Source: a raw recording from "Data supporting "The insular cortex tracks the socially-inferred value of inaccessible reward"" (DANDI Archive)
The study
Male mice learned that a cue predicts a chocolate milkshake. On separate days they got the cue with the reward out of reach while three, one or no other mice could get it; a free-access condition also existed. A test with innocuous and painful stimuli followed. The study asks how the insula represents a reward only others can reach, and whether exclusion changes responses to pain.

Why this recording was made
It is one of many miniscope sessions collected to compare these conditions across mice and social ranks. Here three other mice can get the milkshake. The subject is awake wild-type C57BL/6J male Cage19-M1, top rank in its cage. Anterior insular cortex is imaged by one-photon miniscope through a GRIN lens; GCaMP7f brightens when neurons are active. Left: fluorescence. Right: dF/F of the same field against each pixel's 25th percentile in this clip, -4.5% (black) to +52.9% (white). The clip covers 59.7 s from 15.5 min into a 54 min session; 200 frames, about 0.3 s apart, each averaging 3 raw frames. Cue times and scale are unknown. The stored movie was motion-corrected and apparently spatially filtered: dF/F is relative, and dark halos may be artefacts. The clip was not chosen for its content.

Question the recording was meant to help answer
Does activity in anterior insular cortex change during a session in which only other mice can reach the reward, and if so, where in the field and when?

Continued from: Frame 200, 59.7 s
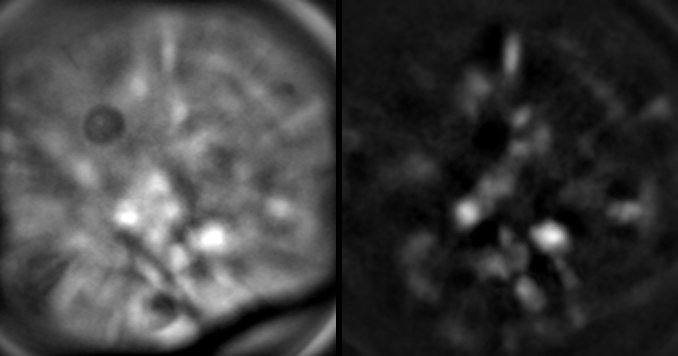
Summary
Anterior insula combines bodily, taste, motivational and social signals. Its spiking neurons admit calcium, which GCaMP7f reports with a lag. Over this minute, small groups of cells took turns, often ramping over 1–3 s and then taking several seconds to halve. In mouse visual cortex, jGCaMP7f halves in about 0.1 s (median) after a stimulus ends (PMC10060165), so the long signals here probably mean continued, slowly tapering firing.

A pair near the vessel opened the clip. A dominant neuron took over by 4.8 s and peaked near 6 s; a teardrop neuron, a vessel-side source and their neighbours joined by 8–12 s, and this group waned through 16.5 s while another vessel-side cell rose. Activity then spread between patches near the vessel and deeper in the field. Strong vessel-side firing followed at about 37–46 s, then the teardrop neuron again at 51 s, and a strong source by 55 s that was still bright at 59.7 s.

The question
The movie answers this partly. Activity does change within the clip, in scattered local sources around the vessel and through the middle and one side of the field. The tissue on the other side stays mostly near baseline, possibly from weaker expression or focus. The clearest changes are the dominant neuron by 4.8 s, the teardrop neuron at 7–9 s and again at 49–51 s, and the source rising at 52–55 s, all with raw support. Between about 5 and 10% of the field is active at any time, but which part changes.

It cannot show whether exclusion causes any of this: there are no cue times or behaviour, and a within-clip baseline hides tonic changes. The stored movie also keeps its mean brightness constant to within about 0.1%, so a field-wide response could not have been seen. A tone-only recording and a one-mouse recording from the same archive show similar scattered, seconds-long activity, so this pattern is not special to exclusion by three mice.

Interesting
1. Individual sites fire repeatedly. The deeper lobe of the opening pair is active at 0 s, silent at 30.3 s, and active again at about 37–46 s and from 53 s to the end; the teardrop cell has two bouts about 40 s apart, with the same position and outline. Confidence is high that the teardrop is one neuron and moderate for the vessel-side site, where a second cell overlaps. Test by extracting and tracking cells across the full session, then comparing recurrence with shuffled timing.

2. Neurons hold activity for seconds while neighbours differ in timing. This could reflect persistent firing or slow motivational or bodily input passed among subgroups; in other mice, insular populations ran through stereotyped sequences during goal-directed reward anticipation (PMC11063631), and a minority of agranular insular cells tracked social contact (PMC7529241). Confidence is moderate for the slow signals and low for ordered sequences. Test with deconvolution, checks for repeated order, and alignment to licking, movement, other mice and cue times.

3. Dark pockets beside the vessel mostly cover or border the sites of cells active at other times, including the opening pair at 30.3 s. Silence after firing and filter halos next to bright neighbours probably explain much of them. The tissue stays in register to a few percent of a cell's width, so sideways movement is a poor explanation; blood flow, known to contaminate this kind of imaging (PMC5871355), and focus drift are not excluded. Confidence is moderate. Test with unfiltered frames, a calcium-insensitive reference channel and GFP-only mice.

